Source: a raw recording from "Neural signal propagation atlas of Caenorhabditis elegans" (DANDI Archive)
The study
The authors stimulate single head neurons of immobilized but awake C. elegans one at a time, usually about every 30 s, while imaging calcium across the head. They ask how activity propagates from each neuron to the others and how this compares with the anatomical wiring.

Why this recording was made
It is a short excerpt of one of many recordings collected to build the atlas, not chosen for what it shows. The animal is an L4 larva, wild-type background (strain AML462), with nuclear GCaMP6s (brighter = more calcium) and the light-activated actuator GUR-3/PRDX-2 throughout its neurons. Small spots are neuronal nuclei; much larger blobs are probably not neurons. Left: fluorescence. Right: change from the first 7 s (orange up, blue down, saturating at ±65%), each frame averaged with the one before. Two-photon pulses: aimed at IL1VR at 7.3-7.8 s (ring at 67% from left, 34% from top of each panel, drawn from 3 s before, red during the pulse) and at an unidentified neuron at 38.1-38.6 s (position not marked). Each frame is a maximum projection of about 25 spinning-disk planes, 2 volumes/s, 58.49 s in all, so depth is lost. Motion and bleaching are uncorrected: movement gives paired orange and blue edges, and a flash only during a pulse can be laser artefact. Scale not recorded; the view may be rotated or mirrored.

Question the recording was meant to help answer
Does calcium change in the targeted neuron or in other neurons after each pulse, and if so where, when and in which direction?

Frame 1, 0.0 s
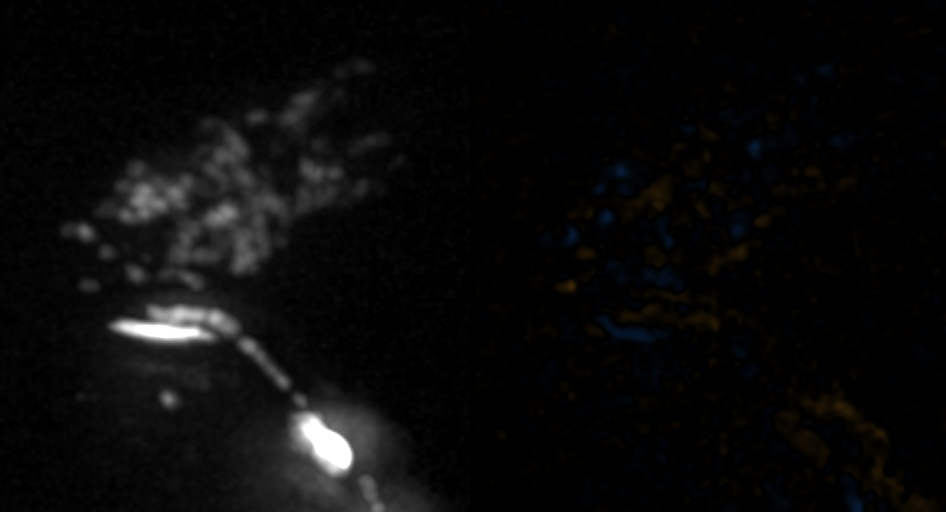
This is the head nervous system of an awake, immobilized L4 worm. Most head neurons lie in ganglia around the nerve ring, where their processes exchange chemical and electrical signals, and neuropeptides carry slower, wireless signals. Confinement of GCaMP6s to nuclei makes each neuron a spot in a crowded cluster, so the processes stay unseen and the reported calcium somewhat lags and smooths that at the membrane.

The first target, IL1VR, is one of six IL1 inner labial neurons. From other work, these are glutamatergic mechanosensory cells of the lips that synapse onto RMD motor neurons, which drive head muscle, and take part in foraging head movements [PMC4321700]. Its mapped location falls in the sparser part of the cluster, probably the anterior ganglion, so the nose probably lies on that side. Two-photon light should activate GUR-3/PRDX-2, depolarize the cell and raise its calcium; whether partners then rise, fall or ignore it is the test.

No pulse has yet been delivered, so the network is at rest or spontaneously active. Nuclei differ in brightness, reflecting both calcium and expression, and deviate only weakly and patchily from their 7-s mean, without a coordinated pattern. The paired edges along the large bright streak, probably non-neuronal, suggest slight movement.

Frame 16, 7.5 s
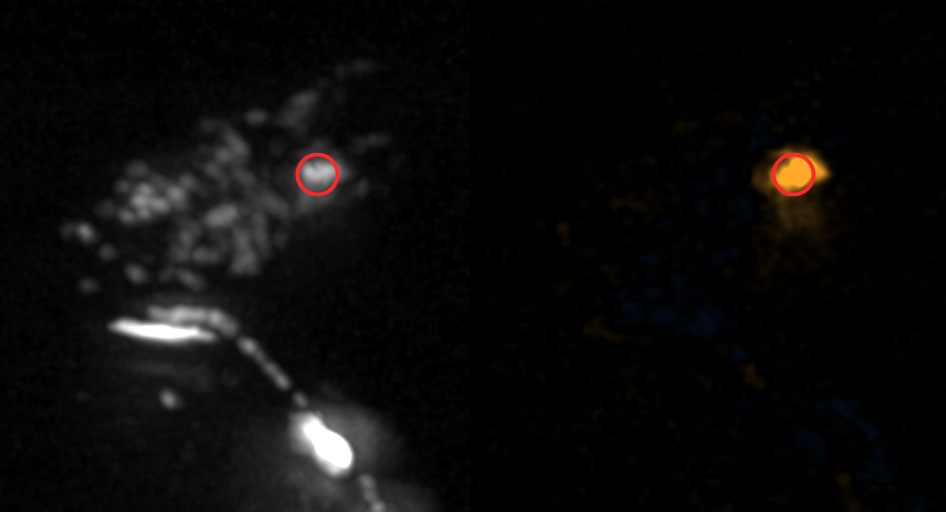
IL1VR is now being driven by light, so GUR-3/PRDX-2 should be starting to depolarize it and let calcium in. The signal at its mapped position jumps past the display limit in this pulse frame, to over three times its earlier brightness, after staying near baseline before. That jump cannot yet be read as calcium: the two-photon beam can itself excite GCaMP6s, and the glow covers several nuclei and trails off into the empty space beside the cluster, where there is no neuron to report calcium. This suits stray or out-of-focus pulse light better than indicator confined to a nucleus. Real calcium entry may lie underneath, and the nuclei packed beside the target are probably illuminated too. A signal that outlasts the pulse would separate the two.

Elsewhere no neuron responds clearly. Before the pulse, nuclei flickered weakly with changing sign, and the large streak alternated similarly, so slight movement and noise explain most of it. This quiet baseline helps, but any propagated response, slowed further by nuclear calcium, has had almost no time to appear.

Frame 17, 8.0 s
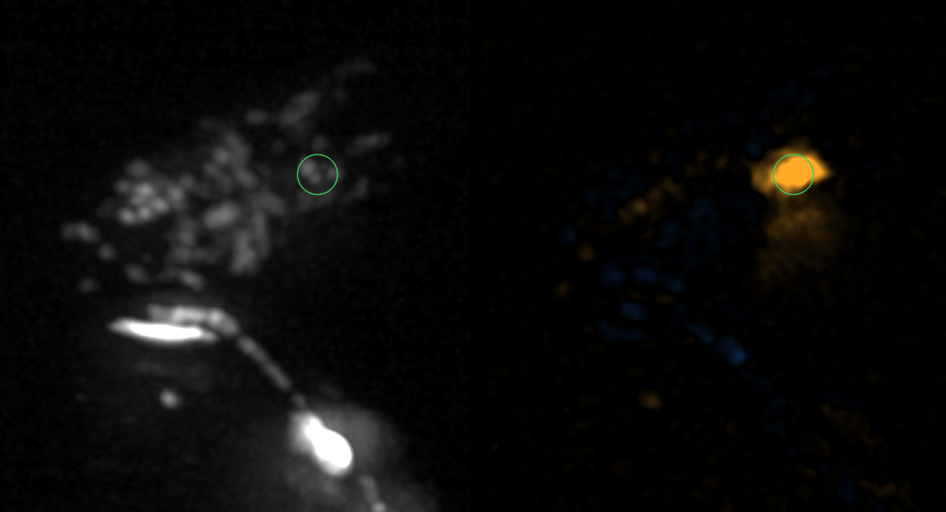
IL1VR's light drive has just ended, and most of the signal at its position has vanished with it. GCaMP6s releases calcium over a second or more, and nuclear calcium is usually slower still, so a collapse this fast means the flash was mainly light from the pulse. The strong increase still displayed there is carried over by averaging with the pulse frame, so it is not evidence of a lasting response.

The raw fluorescence inside the target site has nevertheless changed. The nucleus at the centre is about a third dimmer than before the pulse, while the one beside it is about half again as bright and a third, on the anterior side, is also somewhat brighter. A drop completed within half a second is too fast for calcium to leave nuclear GCaMP6s, so bleaching of the nucleus under the beam is likely. The brighter neighbours could be a first calcium rise, in IL1VR itself if its nucleus lies slightly off the aim, or in cells caught by the light; one volume cannot yet exclude leftover pulse light or a small local displacement.

Among the other neurons, a few nuclei in the dense cluster deviate weakly up and others down. These changes are about as small as the earlier flicker, and slight movement could cause them, so no partner has clearly responded.

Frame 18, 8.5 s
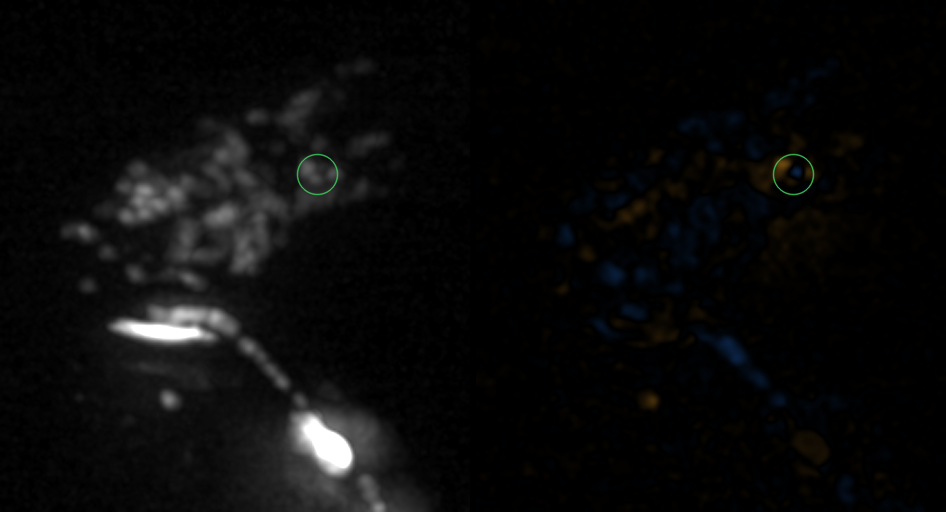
The neurons inside the target site keep a small change that outlasts the pulse, although nothing like the flash remains. In this first view free of pulse light, the nucleus on one flank is still clearly brighter than before and the one on the anterior side somewhat brighter, while the centre stays about a third dimmer. Pulse light cannot explain changes 0.7 s after it ended, and the surrounding nuclei have hardly moved, so a modest calcium rise in one or two nuclei at the site is the likelier reading. One of them may be IL1VR slightly off its mapped position, or both may be neighbours that shared the beam. The central decrease came too suddenly for calcium clearance and is probably local bleaching; it is not good evidence of inhibition. A local shift of nuclei within the site is not fully excluded. GUR-3/PRDX-2 can act slowly, probably through a peroxide-sensing relay, so a larger delayed response remains possible.

Elsewhere, several nuclei on the side of the cluster nearest the bright streak, and part of the string of bead-like nuclei beside it, stay slightly below baseline. The string probably belongs to the retrovesicular ganglion and ventral cord, which trail behind the head ganglia. Part of it was already dimming before the pulse, so its decline need not come from IL1VR. Bleaching, movement or spontaneous activity could explain these weak changes as well as signalling, so propagation is not yet shown.

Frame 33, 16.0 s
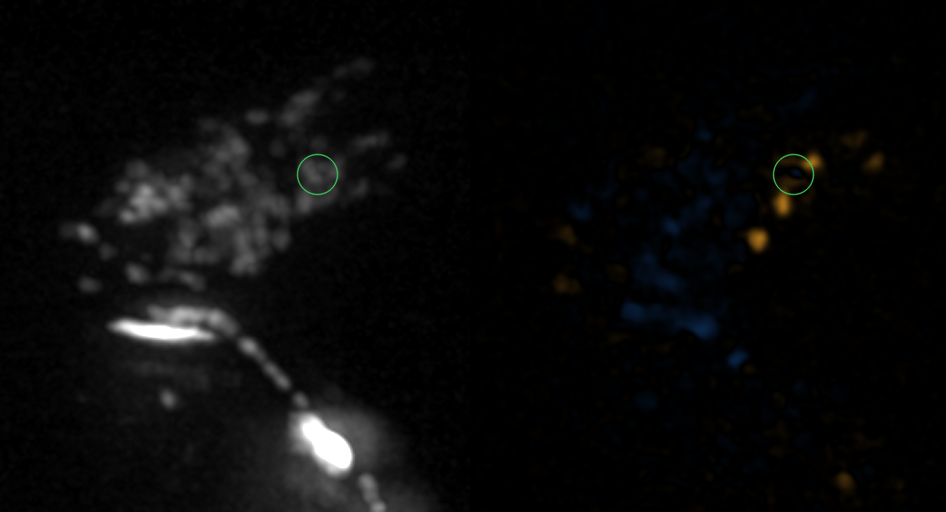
A group of neurons around IL1VR is raising its calcium several seconds after the pulse. A dim nucleus on the target's anterior flank starts to brighten at about 11 s and roughly triples by 15 s. A second, farther back along the cluster's edge, becomes visible at 13-14 s and strengthens through 16 s, and a third, between it and the target, takes off at about 15.5 s. Two more isolated nuclei, one nearer the nose and one at the cluster's opposite end, begin modest rises at about 13 s. The strongest are compact increases without matching decreases beside them and are present in raw fluorescence, so calcium entry explains them better than movement.

Inside the target site, the early increase of one flanking nucleus lasts until about 15 s and then eases, while the centre, probably bleached, is slowly recovering. A start 3-8 s after the pulse is late for fast synapses alone but not for this stimulus: in another animal of the same dataset, a targeted RMDDR neuron keeps gaining calcium for about 10 s. Peptide signalling, slow GUR-3/PRDX-2 activation by stray light, or spontaneous shared activity are all possible; one trial cannot separate them.

Deep in the cluster and along the bead string, a set of nuclei is steadily losing signal, by 20-30% at 16 s, while nuclei close by hardly change. Falling calcium in a subset of neurons could explain that selectivity; focus drift is the main rival.

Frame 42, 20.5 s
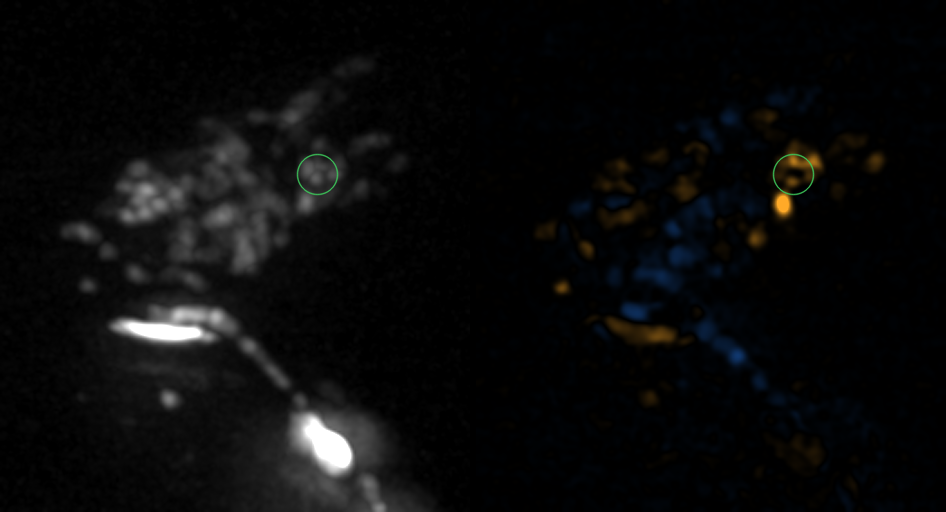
The neurons around IL1VR are now following different courses, so they do not share one rising and falling drive. The nucleus just behind the target keeps gaining calcium, strengthening from 16 s and reaching the display limit by about 19 s, when its raw fluorescence is almost three times baseline. Its sustained climb suits prolonged depolarization, smoothed by slow nuclear calcium. The more posterior nucleus also keeps rising at first, wavers, peaks at about 18-19.5 s at roughly twice its baseline, and then drops quickly by 20.5 s. The one on the anterior flank stays raised, and the isolated nucleus nearer the nose has about doubled.

At the target site's edge, a further increase emerges at about 16 s and has become clear by 20.5 s, and the central decrease shrinks as it brightens. This may be a late rise in IL1VR or an overlapping neighbour. Beginning about 8 s after the pulse, it could still belong to a slow light-driven response, but spontaneous activity fits as well.

The scattered increases across the cluster at 20.5 s arrive with a stronger edge on the bright streak, as at 17.5 s, so slight movement probably explains most of them. Local activity is real; its cause remains open.

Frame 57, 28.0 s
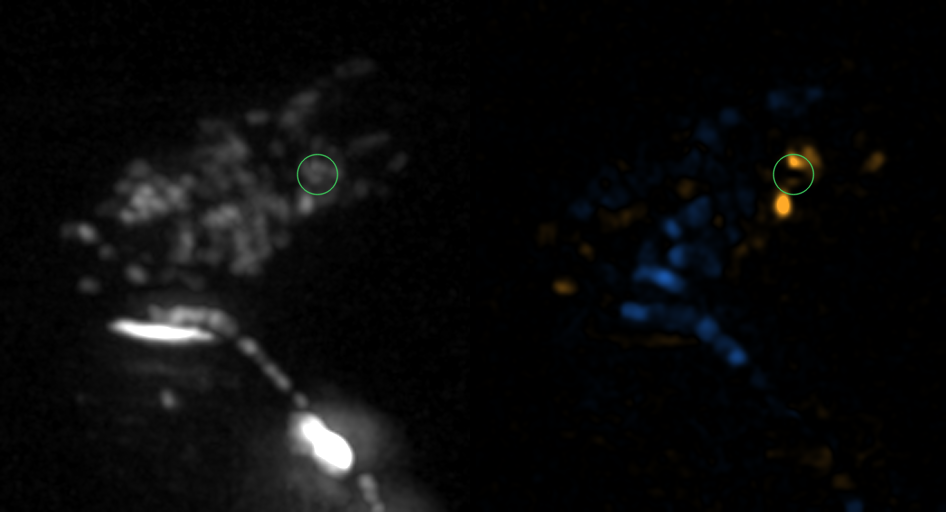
The neurons around IL1VR stay split. The one just behind the target holds its calcium at the display limit from 20.5 to 28 s, about 9 s in all since it got there. In raw fluorescence it stays almost three times as bright as at rest through about 27 s and is slightly lower by 28 s, which suits a sustained depolarized state better than a brief transient. The nucleus at the target site's edge continues its gradual climb, peaks at about 25 s near three times its baseline and stays raised, while the centre remains near baseline. This could be IL1VR slightly off its mapped position or an overlapping neighbour; climbing for about 10 s, it resembles a slow response or spontaneous activity more than direct fast drive. The more posterior nucleus keeps falling but is still slightly raised, and isolated nuclei nearer the nose and at the cluster's far end remain up.

The scattered increases at 20.5 s largely fade by 22 s together with the streak's edge, supporting movement.

The decreases in the deep cluster and bead string hold nucleus-sized positions and persist, reaching about 35-60% while many nearby nuclei change little. Uniform bleaching does not produce such contrast, so a slow calcium decline in these cells, or uneven focus, fits better. Because part of the string was already falling before the pulse, inhibition by IL1VR remains unsupported.

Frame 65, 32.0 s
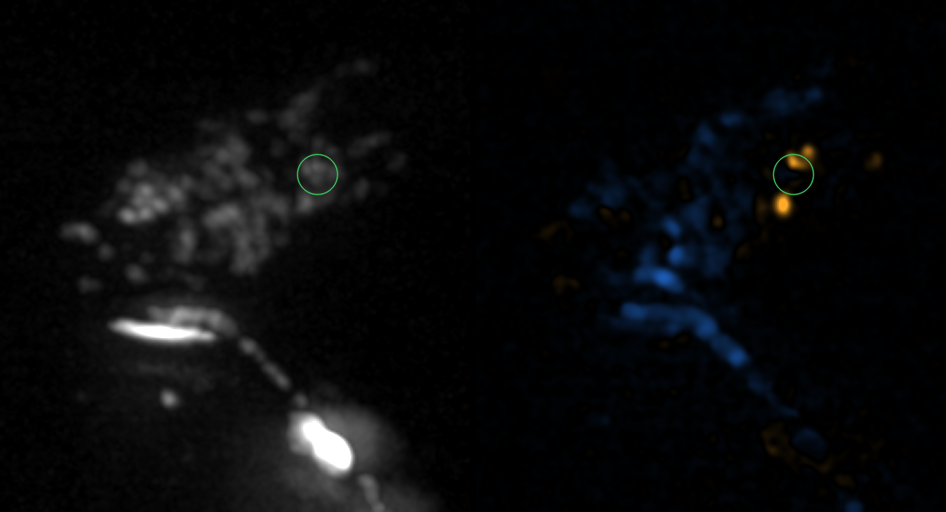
The active neurons around IL1VR are settling rather than recruiting others. The one just behind the target is losing calcium: its raw fluorescence falls from about two and a half times baseline at 28 s to about twice baseline at 32 s, and its saturated core shrinks. It looks fuller again at 31.5 s, but it wavers in step with small displacements of the bright streak, so the slow fall is the reliable part. The nucleus at the target site's edge stays raised, a second beside it on the anterior side reaches its highest level, and the one on the anterior flank weakens, while the target's centre remains near baseline. IL1VR itself still cannot be picked out as a strong responder.

The same deep nuclei and bead string continue to lose signal, now about 35-60%, and a much weaker loss spreads over the rest of the cluster. Bleaching or a gradual focus shift may account for the weak shared part; the large, selective part suggests either falling calcium in particular neurons or cells leaving focus. Nothing ties it to synaptic inhibition. The band of increases in the cluster at 30-30.5 s comes and goes with the streak's edge, again suggesting movement.

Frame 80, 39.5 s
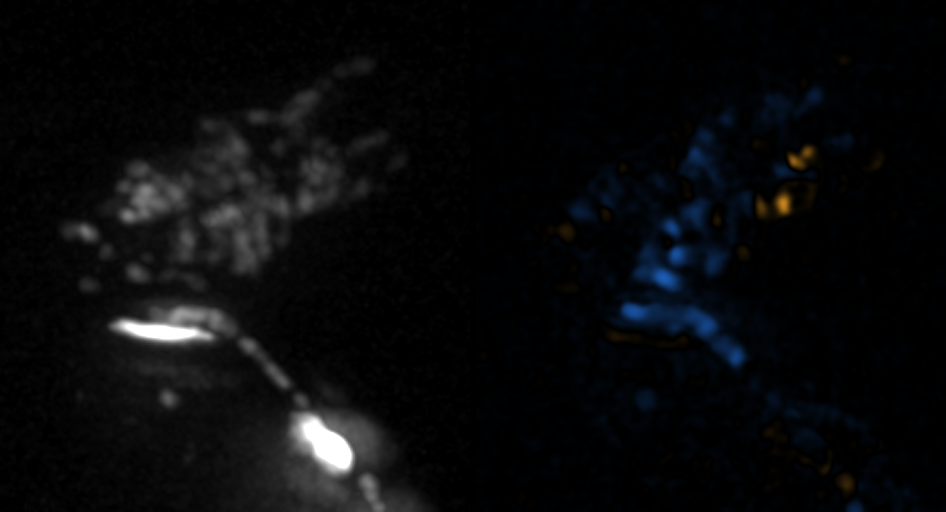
The long calcium rise in the neuron just behind the IL1VR site is subsiding, and the second stimulus has not produced a clear response. That neuron drops below the display limit between 32 and 34.5 s and then eases slowly, staying well raised through 39.5 s. This continues the fall that began near 28 s, probably slow repolarization and calcium clearance. It looks fuller at 36 s, dimmer at 38 s and fuller again at 39.5 s, in step with small displacements of the bright streak, so slight movement or refocusing probably explains the wavering.

Unlike the first pulse, the second leaves no local flash anywhere in view; its target may lie outside the field, or be too weakly lit to see. By 39.5 s, about a second after the pulse ended, the side of the neuron behind the IL1VR site is slightly raised and a faint increase appears on its anterior side. The former was already present at 36-36.5 s, before the pulse, so it is not a response; the latter is very faint.

The nuclei at the IL1VR site's edge remain raised, while the deep nuclei stay low. Because both patterns predate the second pulse, neither is evidence of its propagation.

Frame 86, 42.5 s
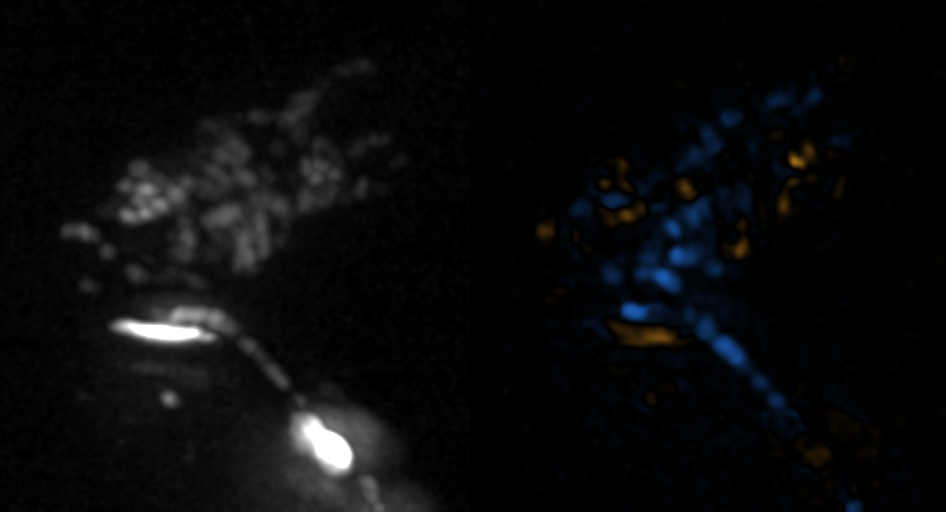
A neuron farther back along the cluster's edge brightens after the second pulse, but it is a weak candidate for a response. It is barely raised at 39.5 s, becomes a compact spot by 40-41 s and is still raised at 42.5 s, about 30-45% above rest. A start 1-2 s after the pulse would suit synaptic or gap-junction input followed by slow nuclear calcium. But the same spot rose about as much at 29.5-31 s, before any second pulse, and it partly wavers opposite to the neuron behind the IL1VR site, as sample movement could cause. It sits about one nucleus deeper in the cluster than the neuron that peaked around 18-19 s, which is now back at baseline, so it is probably a different cell. Spontaneous activity or movement is therefore the likelier explanation.

The two faint increases beside the neuron behind the IL1VR site do not grow. That neuron stays moderately raised through 42 s, then appears to weaken sharply. This last drop, and the new increases at the cluster's far end, arrive with a stronger edge on the bright streak and a shifted bead string, so movement probably explains them. The deep nuclei remain low.

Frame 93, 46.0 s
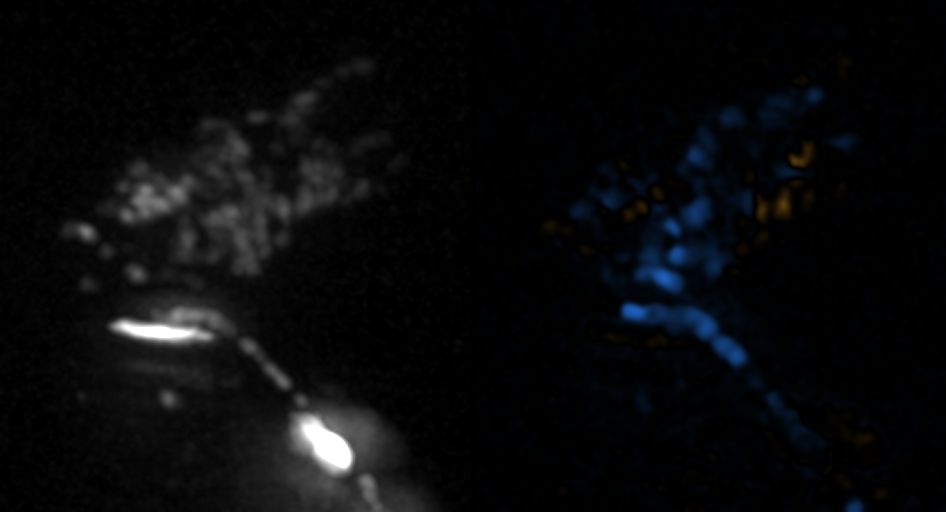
The neuron farther back along the cluster's edge does not sustain its rise, so the candidate response to the second pulse now looks weaker still. It fades by 43.5-44 s, reappears at 45 s and is almost gone at 46 s. The neuron behind the IL1VR site does the reverse, recovering at 43.5-44 s, dipping at 45-45.5 s and strengthening again at 46 s. Nuclear calcium reported by GCaMP6s should not swing this quickly in neighbouring cells, and the bright streak moves at the same moments. Small head movements, perhaps muscle twitches or pharyngeal pumping, probably carry nuclei in and out of alignment. Displacements of this size were present from the start of the recording, so they are not a reaction to the pulse.

The nucleus at the IL1VR site's edge stays raised but dims somewhat by 46 s, consistent with its older activity slowly subsiding. The deep nuclei and bead string remain low without a new step, which fits their earlier gradual decline. No neuron shows a convincing response almost 8 s after the second pulse.

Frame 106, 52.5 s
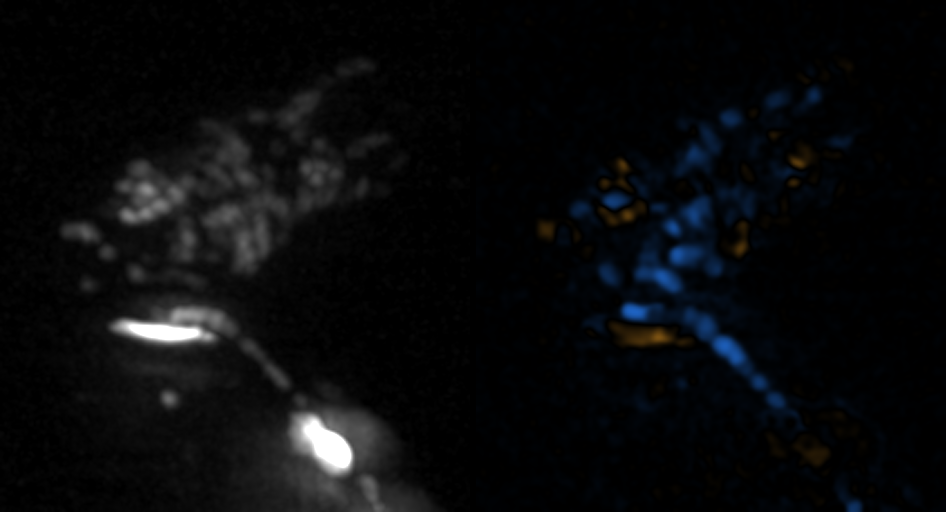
The long calcium rise in the neuron just behind the IL1VR site has largely ended. Still clearly raised at 46-47 s, it breaks into weak patches by 49 s and is close to baseline at 52.5 s. Movement makes any single dip unreliable, but it no longer regains its earlier level, so repolarization and slow nuclear calcium clearance probably explain the overall decline. Its activity thus lasted more than 30 s, outliving any brief drive from the first pulse. The nucleus at the IL1VR site's edge stays modestly raised, again showing that these neighbours follow separate courses.

The neuron farther back along the cluster's edge reappears at 48, 50.5 and 52.5 s but fades between. Its strongest returns coincide with a stronger edge on the bright streak, and at 52.5 s with paired changes in the far cluster, so movement remains the likelier cause. The deep nuclei and bead string stay low, without a new step. About 14 s after the second pulse, no delayed response is evident either.

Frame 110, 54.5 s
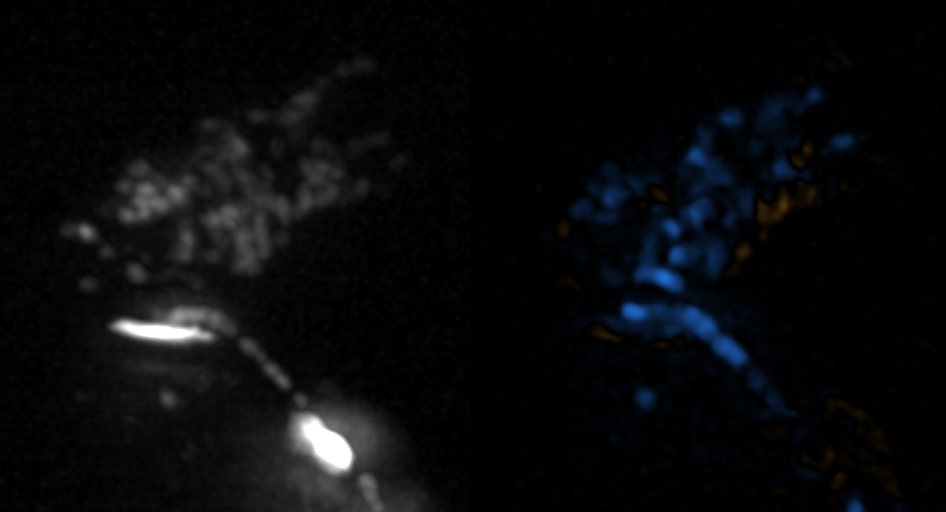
The neuron just behind the IL1VR site shows a modest increase again, although its long activity had largely ended. The rise is faint at 53.5 s and forms a clear band along the cluster's edge by 54-54.5 s, still far below its earlier plateau. As it returns, the streak's edge fades, the paired changes at the far end of the cluster disappear and the neuron farther back along the edge weakens. This reciprocal pattern, seen before, suggests the head is relaxing from a small shift and bringing a still slightly raised nucleus back into its baseline position, although some renewed calcium entry is possible.

The nuclei at the IL1VR site's edge are weak remnants of their earlier rise, either from subsiding activity or partly from the same shift. The deep nuclei and most of the bead string stay about 50-70% low, whereas the loss over much of the cluster is only about a tenth. Bleaching or drift can account for the shared loss, but the deeper, selective one needs falling calcium in those cells or uneven focus as well. About 16 s after the second pulse, nothing points to a response to it.

